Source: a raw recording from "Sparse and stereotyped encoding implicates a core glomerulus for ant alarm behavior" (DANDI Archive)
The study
The authors image odour-evoked calcium responses in living clonal raider ants (Ooceraea biroi) to ask how alarm pheromones are represented across antennal lobe glomeruli and how alike this is between individuals. Alarm pheromones, general odorants and a paraffin oil control are tested.

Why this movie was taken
It is one of many single-odour trials, here the general odorant isopropanol, undiluted, given from 2.3 to 7.3 s. The animal is an adult worker, 97-104 days old, from the unilateral alarm pheromone set. GCaMP6s in olfactory sensory neuron axons brightens as calcium rises. Right antennal lobe; up lateral, right anterior, though the picture may be rotated or mirrored. Two-photon, 0.83 volumes/s, 40 volumes, 0 to 47.18 s, 0.385 µm per pixel. Both panels combine 8 of 33 planes (35-140 µm deep, 15 µm apart), so depth is lost. Left: fluorescence, dim planes brightened. Right: largest dF/F among planes against the first two volumes, black 0% or less, white +150%; falls are not shown. Planes were shifted against sideways movement, but depth drift and bleaching are uncorrected; movement can cause speckle, patches or bright edges. Not chosen for its content; it may be uneventful.

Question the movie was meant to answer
Does fluorescence in the antennal lobe change around the isopropanol stimulus, and if so where, when and for how long?

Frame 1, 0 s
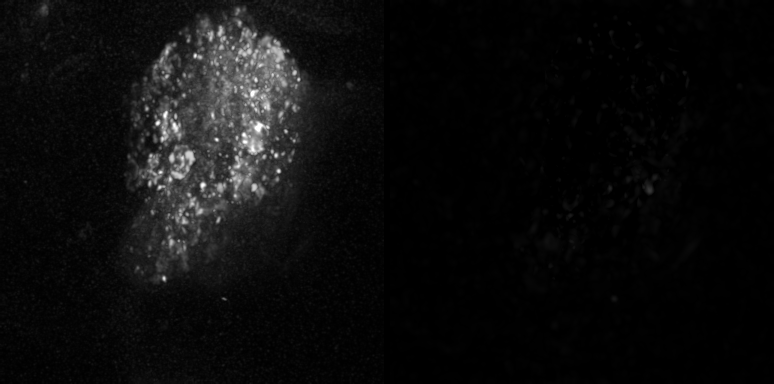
The olfactory sensory neurons of this worker ant are at rest, with isopropanol still about 2 s away. Their cell bodies sit in the antenna, and only their axons, which carry GCaMP6s, reach the antennal lobe seen here. Other work shows that the clonal raider ant lobe holds roughly 500 glomeruli, each generally collecting axons from neurons that share an odorant receptor. An odour that activates certain receptors makes those neurons fire, calcium enters their terminals, and transmitter passes the signal to projection neurons and local interneurons, which carry no reporter here. The trial asks which glomeruli receive sensory input when a general odorant arrives, and for how long.

The axon terminals already glow at baseline, filling the compact lobe and a narrower extension from it, because GCaMP6s is somewhat fluorescent at resting calcium. One ring-shaped cluster is probably a single glomerulus with terminals around its rim. The many bright puncta may be axonal swellings or accumulated reporter, so brightness alone does not mean activity. The dF/F panel is almost empty, with one faint spot in the lobe; this volume is part of its own baseline, so that spot probably reflects noise, slight movement or a small spontaneous fluctuation rather than odour input.

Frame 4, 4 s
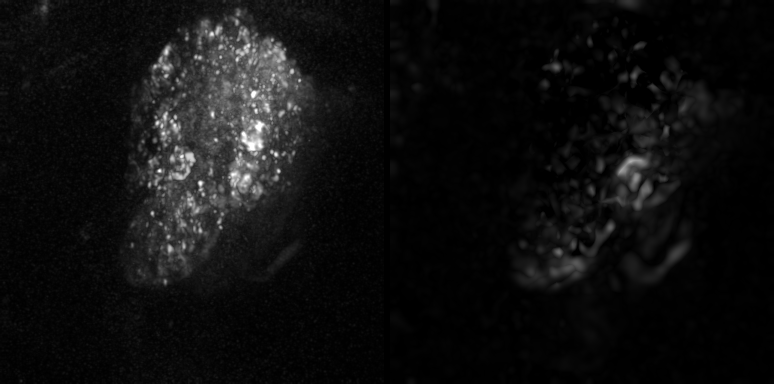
Isopropanol has been on for just over a second, and the olfactory sensory neurons show no input that can yet be told from movement, because the lobe has shifted at the same moment. The clearest GCaMP6s rise is an arc with adjoining patches near one edge of the lobe, roughly 70% above baseline, where a cluster of terminals also stands out in the raw fluorescence. Calcium entering terminals around the rim of one or a few glomeruli could draw such a curve. The ring-shaped glomerulus across the lobe shows little gain, so input, if real, is selective.

The tissue has moved, probably in depth: many puncta have faded or changed, the end of the narrow extension is more sharply outlined, and a band and a haze outside the lobe have strengthened. The arc appeared in the same volume as all of these, so it could equally be a glomerulus carried into the imaged planes. At the opposite lobe margin, away from the extension, a terminal cluster has also gained faintly, by about a fifth. A signal that keeps growing while the anatomy stays put would favour calcium.

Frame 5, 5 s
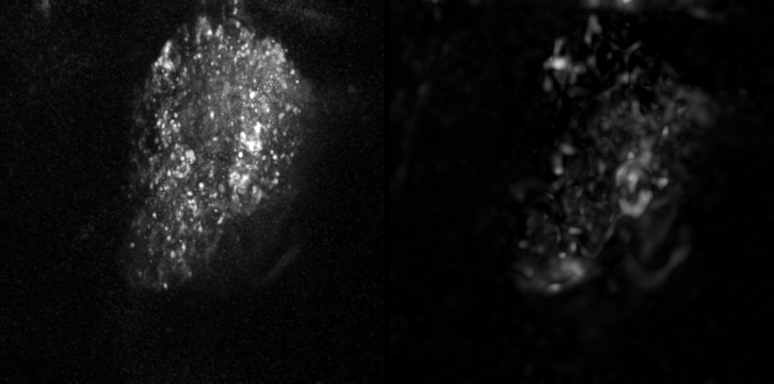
A terminal cluster at the lobe margin opposite the arc has now brightened strongly, as sensory neurons carrying isopropanol input to one or a few glomeruli would make it do. Its GCaMP6s gain has jumped from about 20% to 80% in one volume, roughly 2.5 s after odour onset, and its terminals stand out in raw fluorescence too. It is now the strongest gain in the lobe. Displacement could still contribute, because the ring-shaped glomerulus has lost its clear outline and tissue has appeared beyond the lobe's far end.

The arc has meanwhile weakened, while a U-shaped patch beside it has strengthened, so the two partly enclose a brighter core. Neighbouring glomeruli could be recruited at different times, but the lobe is probably still shifting and bringing different parts of the same terminals into the imaged planes. The faint, wider gain between the arc and the lobe's side could be weak calcium entry or displaced neuropil. The ring glomerulus's low gain says less about selectivity now, because it may have moved out of view.

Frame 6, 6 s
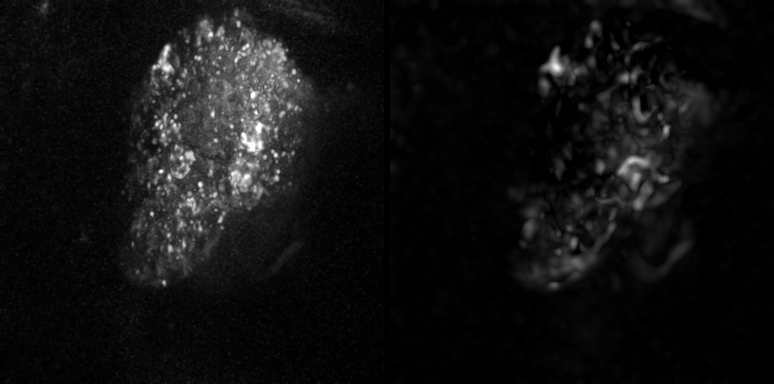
Olfactory sensory neurons are probably delivering isopropanol input to the glomerulus or glomeruli at the lobe margin opposite the arc. The lobe has returned close to the position it held at 4 s, yet the terminal cluster there has gone from about 20% to 90% GCaMP6s gain, and its raw fluorescence is some 40% brighter. A rise that large with the anatomy nearly matched is better explained by calcium entering the terminals than by displacement.

The arc behaves differently. It has strengthened again as the lobe moved back, to little more than its 4 s level, while the U-shaped patch beside it has shrunk to a short strip. A shape that follows lobe position so closely fits terminals shifting through the imaged planes better than the staggered recruitment I suggested at 5 s. The ring-shaped glomerulus is recognisable again and still shows little gain, which restores some of the case for selective input. A hook-shaped patch deeper in the lobe has also gained steadily since 4 s and may be a second, weaker response. The other curved patches, and those along the extension, are probably mostly displacement.

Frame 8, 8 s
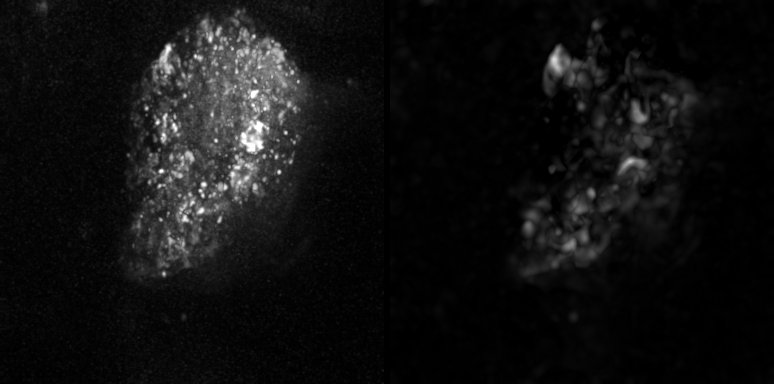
About a second after isopropanol ended, the terminal cluster at the margin opposite the arc still holds much of its calcium. Its GCaMP6s gain reached about 100% around odour offset and is still near 90%. Firing that stops with the odour would leave such a signal fading over several seconds, because terminals must clear calcium and GCaMP6s releases it slowly. The hook-shaped patch has risen a little further, and the lobe as a whole is a few per cent brighter in raw fluorescence than at the start, which could be weak, broad input or displaced neuropil.

The arc still held its strong gain around odour offset; about a second later it is thinner and dimmer, and the core and patches beside it have nearly gone. The band outside the lobe faded over the same interval and the ring-shaped glomerulus lost definition, so the lobe shifted again and the arc's loss cannot be read as calcium clearance. The extension's new rounded patches also appeared with the shift and more likely reflect it than delayed input.

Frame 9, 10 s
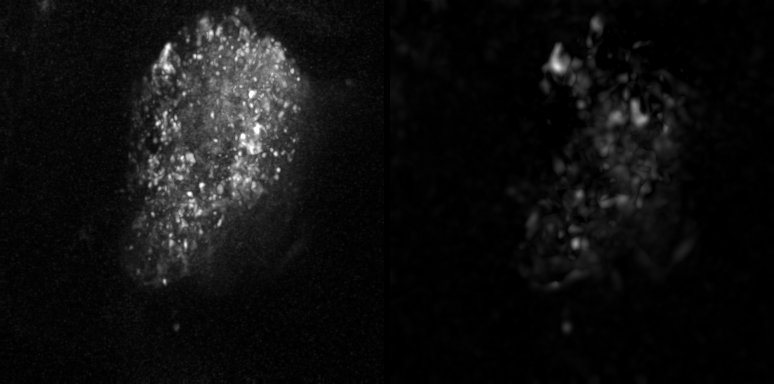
Two to three seconds after isopropanol ended, calcium probably still lingers in the terminals at the margin opposite the arc. The cluster has narrowed to a bright core but keeps about 90% gain and nearly its peak raw fluorescence, although the lobe has shifted again. Holding steady through that shift supports slow clearance from terminals that fired during the odour. The hook-shaped patch has also kept its place and gain, and could be a weaker response of the same kind.

The arc shows no clear continuing signal: its GCaMP6s gain has gone from its former place, leaving a weaker, broken strip nearer the extension. The band outside the lobe returned, the isolated spot beyond the extension's tip changed position, and the extension's end gained a bright rim, so the arc's terminals may simply have left the imaged planes. Most of the extension's rounded patches have faded or been replaced, supporting displacement rather than delayed odour input there. The faint gain across the mid-lobe, which has grown since 8 s, remains ambiguous.

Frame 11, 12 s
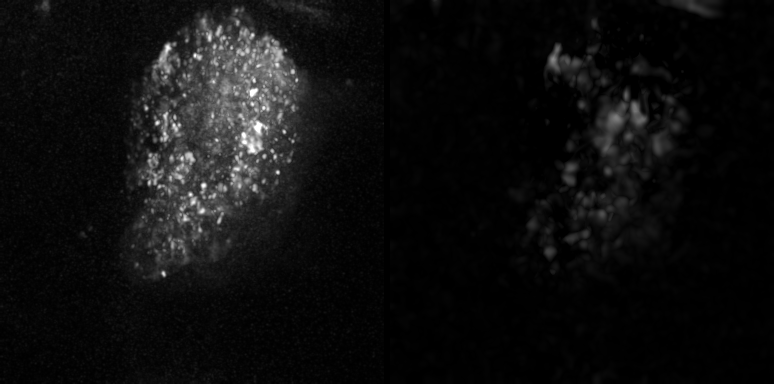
Nearly five seconds after isopropanol ended, calcium is probably clearing from the terminals at the margin opposite the arc. The cluster has lost its bright core, and its gain has fallen from about 90% at 10 s through 75% at 11 s to about 40%, with its raw fluorescence falling in step and its place unchanged. A decline spread over several volumes, rather than a sudden loss, fits GCaMP6s following calcium down. The hook-shaped patch has dimmed more slowly.

The rest is harder to separate from movement. The strip left near the arc's former site thickened at 11 s, then all but vanished by 12 s; with the odour gone, renewed receptor firing is an unlikely cause. The band outside the lobe and the isolated spot beyond the extension also disappeared by 12 s, while streaks of tissue appeared beyond the lobe's far end. Rounded patches beside the hook have broadened and brightened since 10 s. Being smooth and roughly glomerular, they could report late or spontaneous terminal calcium, but they grew as the tissue shifted, so displaced neuropil is more likely.

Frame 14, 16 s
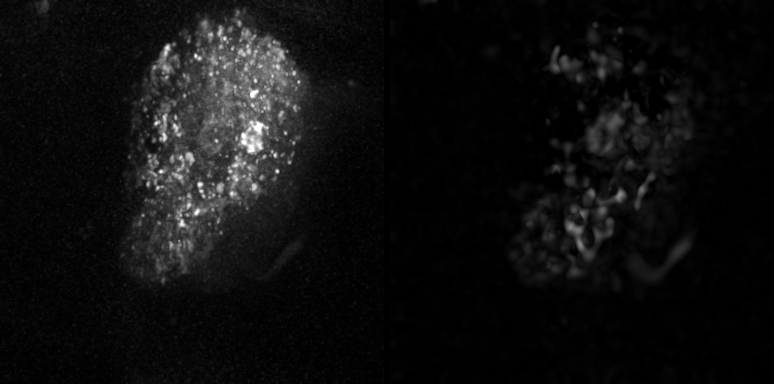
By about eight seconds after isopropanol ended, the calcium signal at the margin opposite the arc has almost run its course. Its terminal cluster retains about 30% gain, in the place it has held since 5 s, so the earlier input has left only a tail. Elsewhere the olfactory terminals show no new change that clearly reports calcium.

The lobe has probably shifted in depth again. The streaks beyond its far end faded as a band outside the lobe emerged, faintly at 15 s and strongly by 16 s. In that last step, thin, curved strips of gain appeared around dark gaps near the base of the extension and along the adjoining lobe edge. Terminals or axon bundles lining glomeruli could form this net, and its sudden arrival with the band favours displacement over delayed odour input. The band is about as strong as at 4 s but the haze is weak and the arc is missing, so this is a different lobe position and does not test what made the arc. The rounded mid-lobe patches have dimmed to a partial ring of probably glomerular neuropil, whose outline changes between volumes as moving tissue would predict.

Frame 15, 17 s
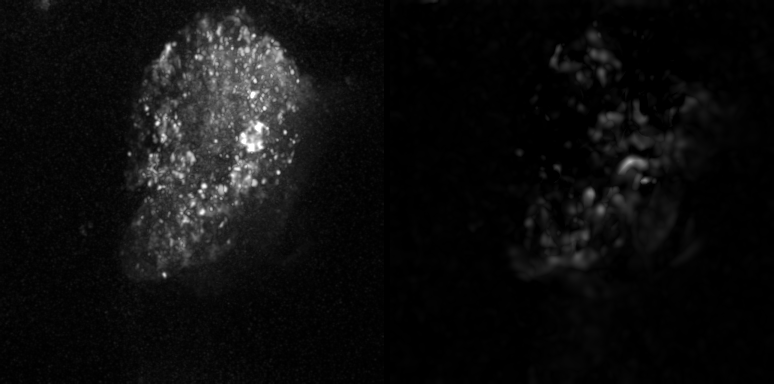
Nearly ten seconds after isopropanol ended, the arc seen during the odour has reappeared in the same place and with the same curve, which makes it much more likely to be terminals carried through the imaged planes than odour input. It again comes with haze beside the lobe and a new rim at the extension's end, the company it kept at 4 s. It lies beside a compact, rosette-like cluster of bright terminals, not beside the ring-shaped glomerulus, and the terminals under it again stand out in raw fluorescence. Brief spontaneous input to one glomerulus could draw the same curve, but would not explain the simultaneous changes outside the lobe.

The net of strips near the base of the extension broke into scattered spots within one volume, just as the band outside the lobe faded, so it too was probably displaced tissue. The mid-lobe partial ring has broken up, favouring displacement over slow decay. The cluster at the opposite margin, by contrast, keeps only a weak gain even though the arc is back, so whatever lit it during the odour was not this movement.

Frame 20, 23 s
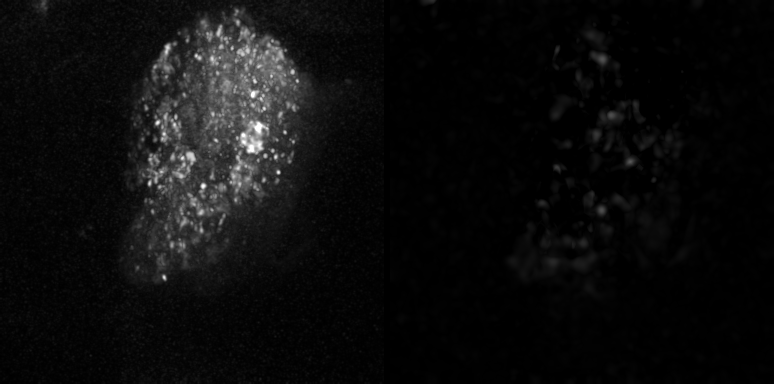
The antennal lobe is probably rocking in depth, and about 16 s after isopropanol ended its olfactory terminals show little GCaMP6s gain anywhere. The arc beside the rosette-like cluster strengthened at 18 s to about its odour-time level, weakened, vanished by 21 s, returned at 22 s with the same curve and hooked inner edge, then was almost gone by 23 s. The haze beside the lobe and the gain at the extension's end rose and fell with it, and the loss of so strong a signal within one volume is rather quick for GCaMP6s, so displaced terminals fit better than repeated firing. The cluster at the opposite margin stayed near 10% or less throughout, even when the arc was as strong as during the odour.

Body movements such as pumping of haemolymph or gut muscle contraction might drive this rocking, though neither is visible. The near-empty dF/F suggests that the lobe is closer to its baseline depth and that no large calcium rise persists. It also overstates the quiet, because fluorescence across most of the lobe dropped by about 7% between 22 and 23 s and falls are not shown. That drop could hide a weak signal, and whether it came from movement or another cause is unclear.

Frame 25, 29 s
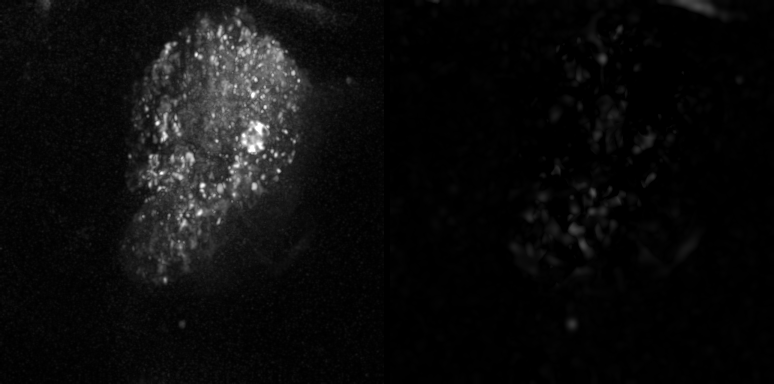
The olfactory terminals are probably at or near resting calcium by now, while the lobe keeps rocking over a smaller range. At 27 s, about 20 s after isopropanol ended, the dF/F is emptier than at 23 s and the isolated spot and the strip beside the extension are gone. The anatomy is about as close to its starting position as at 23 s, and the cluster at the margin opposite the arc, which brightened during the odour, shows no gain, so no large GCaMP6s rise remains there, though bleaching could mask a small one.

The weak speckle then returns by 29 s around the extension's base, together with the spot, the strip and a streak of tissue beyond the lobe's far end, as displacement would predict. The terminal pattern at 29 s closely resembles that at 24 s, but the one at 28 s matches 23 s only loosely. The motion may therefore revisit the same positions without keeping a regular beat, and at this sampling rate any rhythm could be an alias of faster pumping.

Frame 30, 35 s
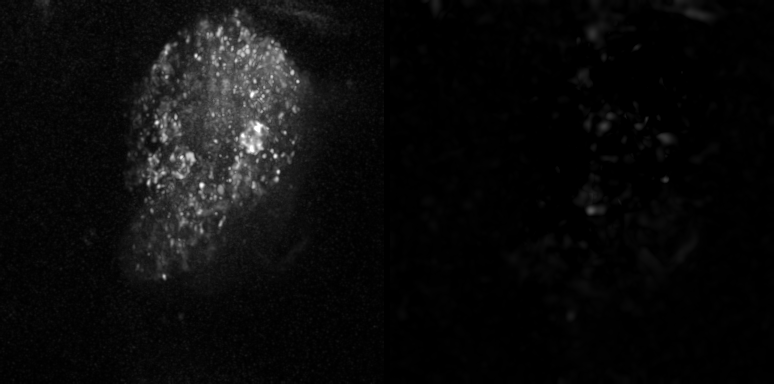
The olfactory terminals show no lasting calcium rise about 28 s after isopropanol ended; the lobe is probably still carrying them through the imaged planes. The arc seen during the odour, beside the rosette-like cluster, reappears in its old place at 33 s, weakens at 34 s and is gone by 35 s. It comes with haze beside the lobe and gain along the extension's end, as at 18 and 22 s, so displacement again explains it better than renewed firing. The cluster at the opposite margin stays dark.

A compact spot near the extension's base brightens at 30 s, dims at 31 s, is strong again at 33 and 34 s, then fades. Its first appearance came with little haze, so a brief spontaneous calcium rise in a terminal swelling is possible, but its raw brightness is no greater than this place showed earlier in the trial, so a bright swelling crossing the planes is simpler.

The volumes at 33 and 34 s do not match those at 28 and 29 s, so the movement is probably irregular.

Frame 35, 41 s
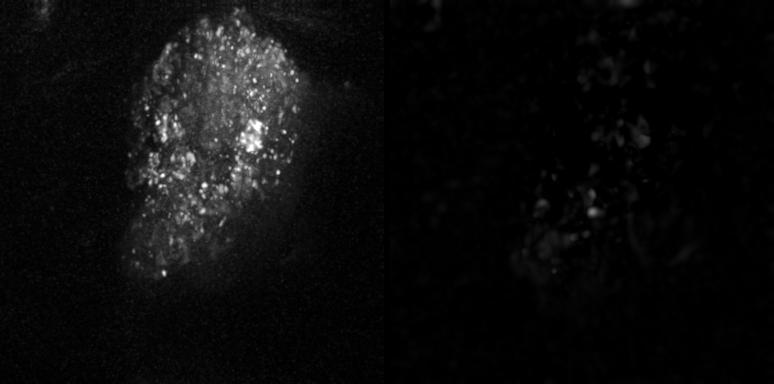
The olfactory terminals still show no separable calcium signal about 34 s after isopropanol ended, while the lobe probably keeps moving through the imaged planes. The arc beside the rosette-like cluster returns at 38 s, again with haze beside the lobe and gain at the extension's end, and is gone by 39 s, when the band outside the lobe sharpens. This repeated pairing strengthens the case for displaced terminals over renewed firing. By 40 s little gain remains except a strip along the extension's end, so no large GCaMP6s rise has persisted.

At 41 s the rosette-like cluster itself gains weakly and its terminals look brighter in raw fluorescence, while the ring-shaped glomerulus is essentially unchanged. Brief spontaneous input is possible, but patches elsewhere in the lobe and extension rise in the same volume, so a depth shift is likelier. The compact spot near the extension's base also recurs at 38 and 41 s, as a bright swelling repeatedly crossing the planes would.

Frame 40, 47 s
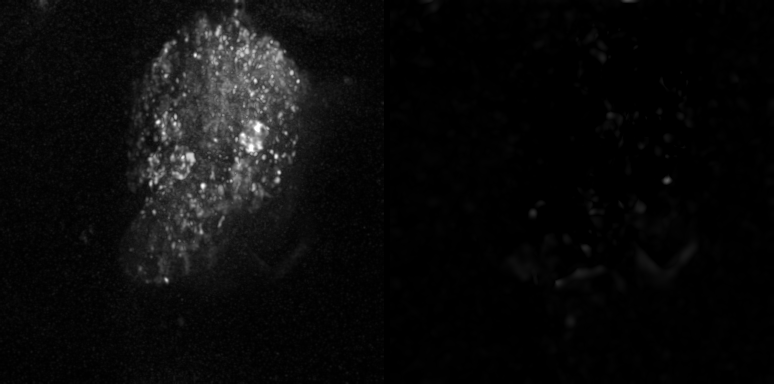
The olfactory terminals end the trial with no lasting calcium rise, about 40 s after isopropanol stopped, while the lobe probably still moves in depth. The arc beside the rosette-like cluster returns at 42 s almost as strongly as during the odour, halves or so by 44 s and is gone by 45 s. The haze beside the lobe and the gain at the extension's end accompany it, so it is better read as displaced terminals than as firing. The compact spot near the extension's base fades and partly revives at 46 s, probably a bright swelling crossing the planes. The rosette did not keep its weak gain from 41 s. By 47 s little remains inside the lobe, but a V-shaped band of unidentified tissue is sharp outside it.

The cluster at the margin opposite the arc showed no gain at 42 s, although the arc was back. It rose once, with the odour, and faded over about ten seconds, so it is the best candidate for an isopropanol response; the arc is not. Recurrence at the same cluster in repeat isopropanol trials, and not with paraffin oil, would settle it.

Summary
Olfactory sensory neurons carry odour information from the antenna to antennal lobe glomeruli, where calcium entry into their axon terminals triggers transmitter release. GCaMP6s reports that entry, but not activity in projection neurons or interneurons. At 0 s the terminals were near their baseline signal. During isopropanol a terminal cluster at one lobe margin brightened, faintly at 4 s and strongly by 5 s, reached about 100% above baseline near odour offset, and faded over the next ten seconds or so. A hook-shaped patch deeper in the lobe rose and fell more weakly and slowly.

An arc of terminals near the opposite edge also brightened at 4 s and stood out until about odour offset. It returned in the same place and shape at 17–19, 22, 33–34, 38 and 42–44 s without odour, mostly with haze beside the lobe and gain at the extension's end. It is therefore better explained by the lobe moving, probably in depth, than by odour input. By 47 s little gain remained inside the lobe.

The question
Yes, fluorescence changed around the stimulus, and one site is probably a response. The margin cluster rose 1 to 2.5 s after onset, outlasted the odour, still had about 40% gain at 12 s and was near 10% by 18 s. It grew from about 20% to 90% between 4 and 6 s while the lobe held nearly the same position, and was far dimmer when surrounding anatomy later came back to a similar position. The hook is a weaker candidate, and the arc is not evidence. One other isopropanol trial, from another ant of similar age, shows gain in a roughly corresponding part of the lobe, though that lobe moves too. Another ant's lobe lit up broadly by 5 s, so responses vary between animals. Earlier work found broad isopropanol responses in young workers that fell more than 57-fold by about 60 days of age (PMC11265976), so a sparse response in this still older worker is plausible. No paraffin oil trial was compared, and a weak, wide response could be hidden by movement and bleaching.

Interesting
1. The most widespread gain fell around the odour, and much of it was probably movement. Isopropanol might provoke antennal, feeding or body movements that displace the brain, although movement also continued later, and loss of fluorescence makes the later volumes look quieter. Confidence is low from one trial. Filming the body while measuring brain depth, with isopropanol and paraffin oil trials, would test this.

2. One glomerulus has terminals that appear concentrated around its rim, outlined at 0 and 47 s. Sensory axons might contact partners mainly in an outer shell. I am moderately sure of the ring, but not of its synaptic meaning, because combined planes can distort it. High-resolution stacks with synaptic and projection neuron labels would help.

3. Many bright puncta stud the terminals at rest. They could be normal axonal swellings, reporter aggregates or, in these older workers, age-related changes. The puncta are clear; their cause is unknown. Comparing young and old workers, using a membrane label and electron microscopy, would separate these possibilities.

